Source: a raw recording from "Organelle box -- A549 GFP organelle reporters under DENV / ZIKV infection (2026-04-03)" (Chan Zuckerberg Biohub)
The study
Live A549 human lung adenocarcinoma cells, each well carrying one GFP-tagged organelle marker, are imaged in 3D every 6 h on a spinning-disk confocal, either uninfected or infected with dengue or Zika virus. With this marker there are 9 dengue fields (well C2), 9 Zika fields (well D2) and 16 uninfected fields (wells A2, B2).

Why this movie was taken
It is one field of the dengue-infected well C2, part of a collection made to compare organelle reporters between conditions; it was not chosen for what it shows. Left: GFP-tagged NCLN, a marker for endoplasmic reticulum, as a maximum projection that may not span the cells' whole depth (gamma 0.7; brightest parts can saturate). Right: label-free phase of the same field, one plane, reconstructed from brightfield. No channel reports which cells are infected. There are 4 frames, at 0, 6, 12 and 18 h after the first; filming began a few hours after virus was added, dose not given. Scale 0.352 µm per pixel. Cells can move, divide or detach unseen between frames. Contrast is fixed; bleaching, drift and focus are not corrected.

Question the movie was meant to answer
Do the ER reporter's distribution and brightness, and the cells' shape and number, change over 18 h in a dengue-infected well, and if so, how?

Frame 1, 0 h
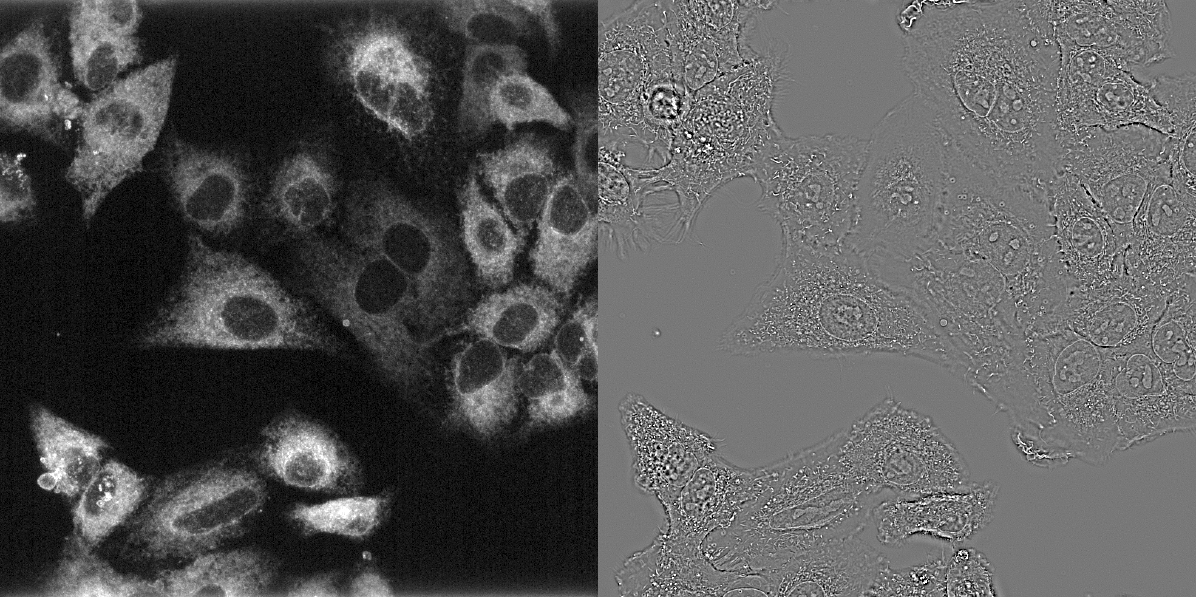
These A549 lung epithelial cells carry GFP on NCLN (nicalin), an ER membrane protein. In other work, nicalin belongs to a complex with TMEM147 and NOMO that works at the translocon, where ribosomes insert multi-spanning membrane proteins (PMC7505659). The reporter therefore traces the ER from the nuclear envelope, which is continuous with it, out to the thin periphery. Dengue depends on this organelle: its polyprotein is made and threaded through the ER membrane, and its replication vesicles bud into the ER lumen (PMC8041242). The experiment asks whether that use reorganises the ER or harms the cells.

A few hours after virus was added, most cells still look well spread and attached, in islands separated by open substrate. NCLN forms a fine meshwork, densest around the nucleus and fading outward, with a thin rim around each signal-free nucleus. Its level differs severalfold between neighbours. A broad, flat area with two abutting nuclei is dim; phase shows a border passing between those nuclei, so they may belong to two overlapping cells rather than one. A bright cell higher in the field instead has two nuclei, or one deeply cleft nucleus, pressed together inside a single cap of ER.

Two neighbouring cells already look abnormal: bright NCLN clumps overlie their nuclei, phase shows coarse vacuole-like granules there, and one carries a bubble about 7 µm across with an NCLN rim. Phase also shows a rounded, refractile cell or remnant in one island. None of this identifies infection, since stress, reporter aggregation or ordinary cell death could explain it. This is the baseline.

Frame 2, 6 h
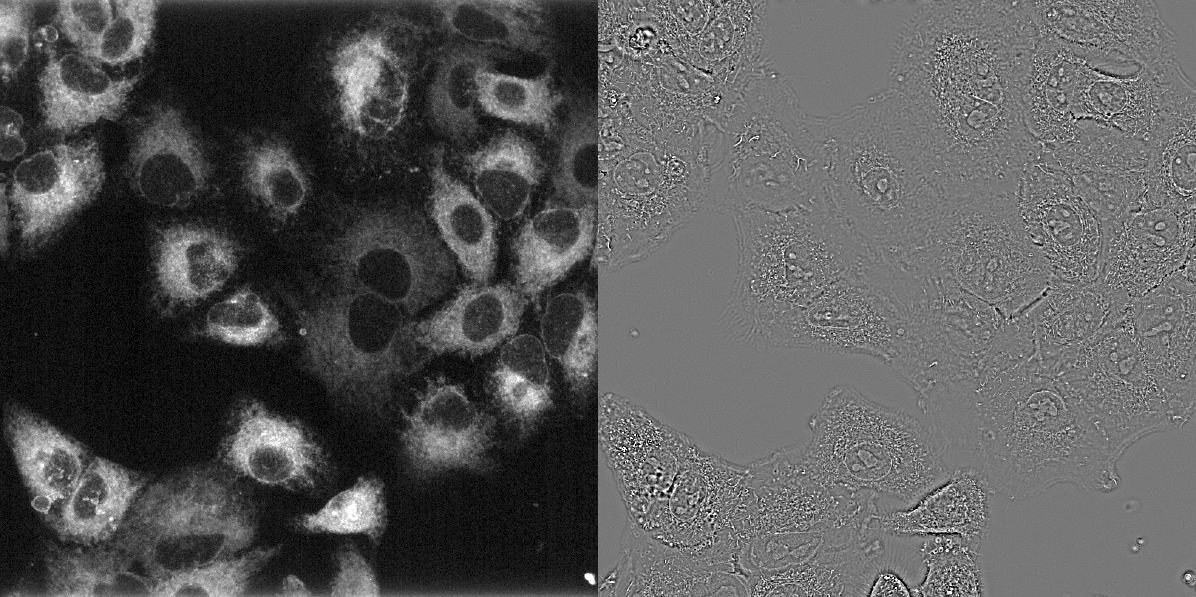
The islands are still growing and rearranging, with no field-wide ER collapse; the area occupied by NCLN-bearing cytoplasm rises slightly, from about 56% to 60% of the field. The large triangular cell at the island's edge has probably divided: two smaller cells with smaller nuclei now sit side by side where it was. Mitosis itself fell between frames, so migration or replacement remains possible. If they are daughters, each has inherited ER and rebuilt a nuclear envelope, since NCLN again outlines both nuclei. Their NCLN is concentrated beside the nucleus, while phase shows thin lamellae reaching well beyond it. This probably reflects thicker cytoplasm around the nucleus and ER not yet extended into the new edges, rather than a viral effect.

Elsewhere cells shift within their islands but stay attached and spread. The dim area with two nuclei stays dim, and phase again shows a border between the nuclei, which favours two overlapping cells. The clumps and the NCLN-rimmed bubble persist in the same lower pair, so those cells tolerate them for at least 6 h. In the dense island, a patch of ER beside one cell's nucleus was already present at 0 h and is now brighter and more compact, enclosing a small cleared spot, perhaps the Golgi or centrosome region. Viral membranes can gather near the nucleus in flaviviral infection (described for Zika in PMC6971992), but ER crowding, cell rounding or stress could look the same, so this does not identify infection.

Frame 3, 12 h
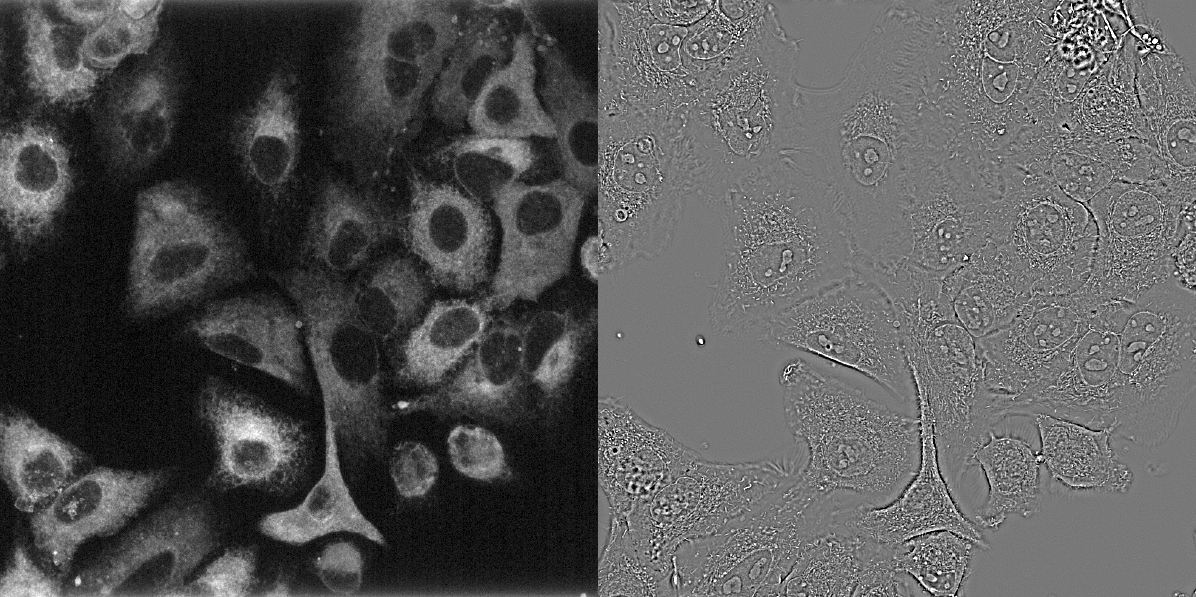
The culture is still dividing and spreading, and the ER is being redistributed along with cell shape. At the island's lower edge, one cell has probably divided: two small, compact cells with clumpy NCLN now sit where it was, joined in phase by a thin link with a refractile dot, possibly a midbody. A similarly linked compact pair occurs in an uninfected field of this experiment, though its ER is smoother. The earlier presumed daughters have flattened, and NCLN now fills them more evenly and less brightly. That supports delayed ER extension after division, though the dimming may largely reflect thinner cytoplasm. The compact bright cell below has probably become the elongated one, with ER running along its process toward the island.

The upper cell with two abutting nuclei shows the strongest change: its perinuclear ER has lost more than half of its peak brightness and now spreads evenly through the cell, arguing against steady virus-driven compaction there. The bright patch beside a nucleus in the dense island has weakened too. The two nuclei of the dim area have come to lie in cytoplasm of different NCLN levels, in keeping with two overlapping cells. Bright clumps over a nucleus and the rimmed bubble remain in the lower pair. Phase shows refractile, vacuole-like material in the upper right island, with small NCLN-rimmed vesicles among it, perhaps a dying cell, but nothing links it to dengue.

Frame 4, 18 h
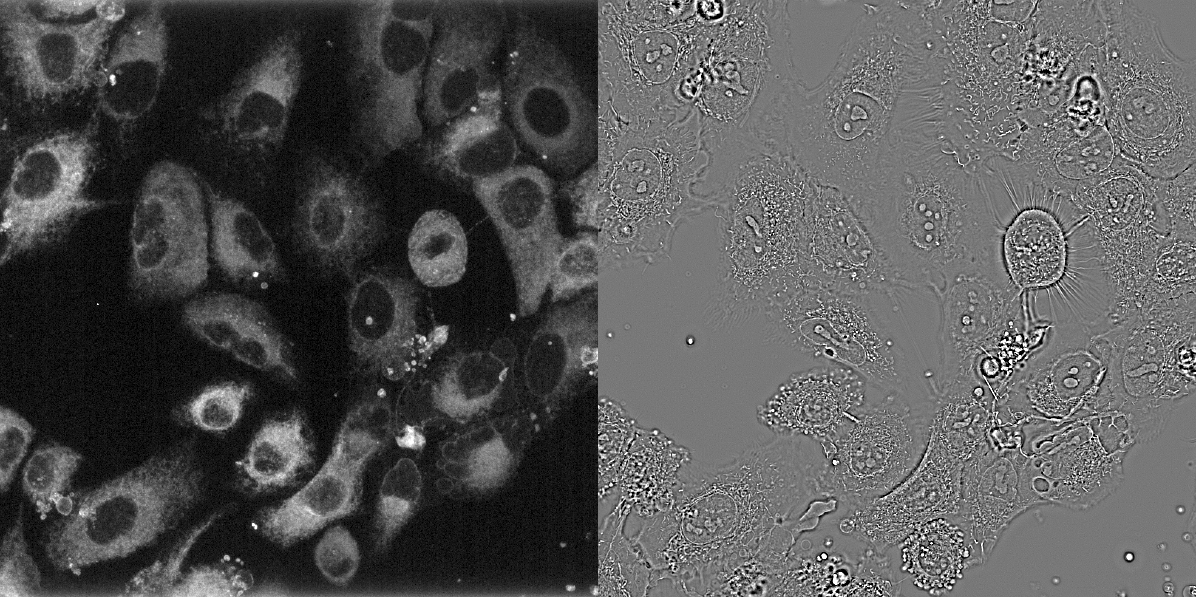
Division and cell death now run side by side. In the upper right island a bright cell has rounded up on retraction fibres; NCLN fills its cytoplasm but leaves an oblique, irregular central gap, as expected when mitotic ER is excluded from chromosomes and spindle (PMC10336565). The bright cell left of the elongated one has probably divided: two smaller ER-rich cells replace it, with a thin rod between them in phase, possibly a midbody, and one is studded with small granules or blebs. The elongated cell has shortened and broadened, withdrawing its long process.

At the lower edge of the right-hand island, bright NCLN vesicles and fragments lie among attached cells, and phase shows refractile remnants there. At least one dense-island cell can no longer be placed, so these may be its remains. The neighbours are not all injured. Two have ER drawn into a cap beside a pale, thin-rimmed oval, but phase shows nucleoli inside each oval, so these are nuclei with their envelopes intact; one-sided ER also occurs in uninfected cells. One of them is probably a compact daughter from 12 h, now spread, which argues that its earlier clumpy ER was not a sign of dying. Beside the next cell, perhaps the other daughter, NCLN is massed next to a cluster of rimmed compartments about 3–8 µm across, which could be swollen vacuoles, blebs or nuclear lobes.

Refractile remnants also appear in the upper left and upper right islands and at the bottom of the field, so cell death is scattered rather than confined to one cluster. Most cells still keep extended ER. Dengue damage is possible, but ordinary death, phototoxicity or failed division could do the same.

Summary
NCLN sits in the ER membrane, so its GFP tag follows the organelle that dengue uses to make its proteins and replicate. At 0 h, A549 cells were mostly spread in islands, with a perinuclear ER meshwork thinning outward and reporter levels that differed severalfold; one pair already carried NCLN clumps and a rimmed bubble. By 6 h, one large triangular cell had probably divided. The presumed daughters held NCLN close to their nuclei, then spread it more evenly by 12 h as they flattened. Another pair of compact cells, probably daughters, appeared at 12 h, while a neighbour drew its ER into a long process that was withdrawn by 18 h. At 18 h, a rounded cell on retraction fibres excluded NCLN from its centre, consistent with mitosis. Bright NCLN fragments and refractile remnants then lay in several islands, most densely at one lower edge, where neighbouring cells kept intact nuclear rims beside one-sided ER. The ER thus mostly followed division and cell shape, with scattered cell death appearing late. The divisions themselves fell between frames.

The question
The movie answers this partly. Distribution and shape clearly change in individual cells, and most cells keep extended ER throughout. The area holding NCLN rises from about 56% to 63% of the field by 12 h, then falls to 59%; in three uninfected fields it rose at every step. The brightest ER dims by about 20% over 18 h, but by 13–26% in those uninfected fields, so dimming is not specific to the infected well. Debris is what differs: bright NCLN fragments increase between 12 and 18 h here and form clusters in two other dengue fields, but not in the three uninfected ones. That fits virus-related death, yet all the dengue fields share one well and infection is unmarked, so well effects are not excluded. Probable divisions at 6, 12 and 18 h add cells, while death and movement across the field edge prevent a reliable net count.

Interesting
1. Thin NCLN rims surround bubbles beside one cell at 18 h, but a rimmed bubble about 7 µm across is already present in another cell at 0 h and is seen beside that pair in every frame. Such bubbles are therefore neither only late nor quickly lethal. They could be swollen ER, as in the paraptosis-like vacuolation described for Zika (PMC6971992), blebs carrying ER, or, at 18 h, nuclear lobes. The rims are fairly clear; their origin is uncertain. DNA, luminal ER, plasma-membrane and viral NS3 or dsRNA labels, compared with the uninfected wells, would separate these.

2. Presumed daughters keep NCLN near the nucleus at 6 h although their lamellae are already broad, and fill out by 12 h. ER extension may lag behind respreading, perhaps through microtubule regrowth. Confidence is moderate, because cell identity is inferred and thickness affects brightness. Imaging every few minutes with microtubule and volume markers would test it.

3. In the bright upper cell, one NCLN line between nuclear areas matches an envelope line in phase, and two rounded nuclei lie there at 12 h. It is probably binucleate or has one deeply cleft nucleus; finer lines could be envelope folds or ER above or below. At 12 h its perinuclear ER spreads out and loses more than half its peak brightness, showing that dense perinuclear ER can be reversible in this well. Confidence is moderate; single optical slices with a lamin label would decide the nuclear form.

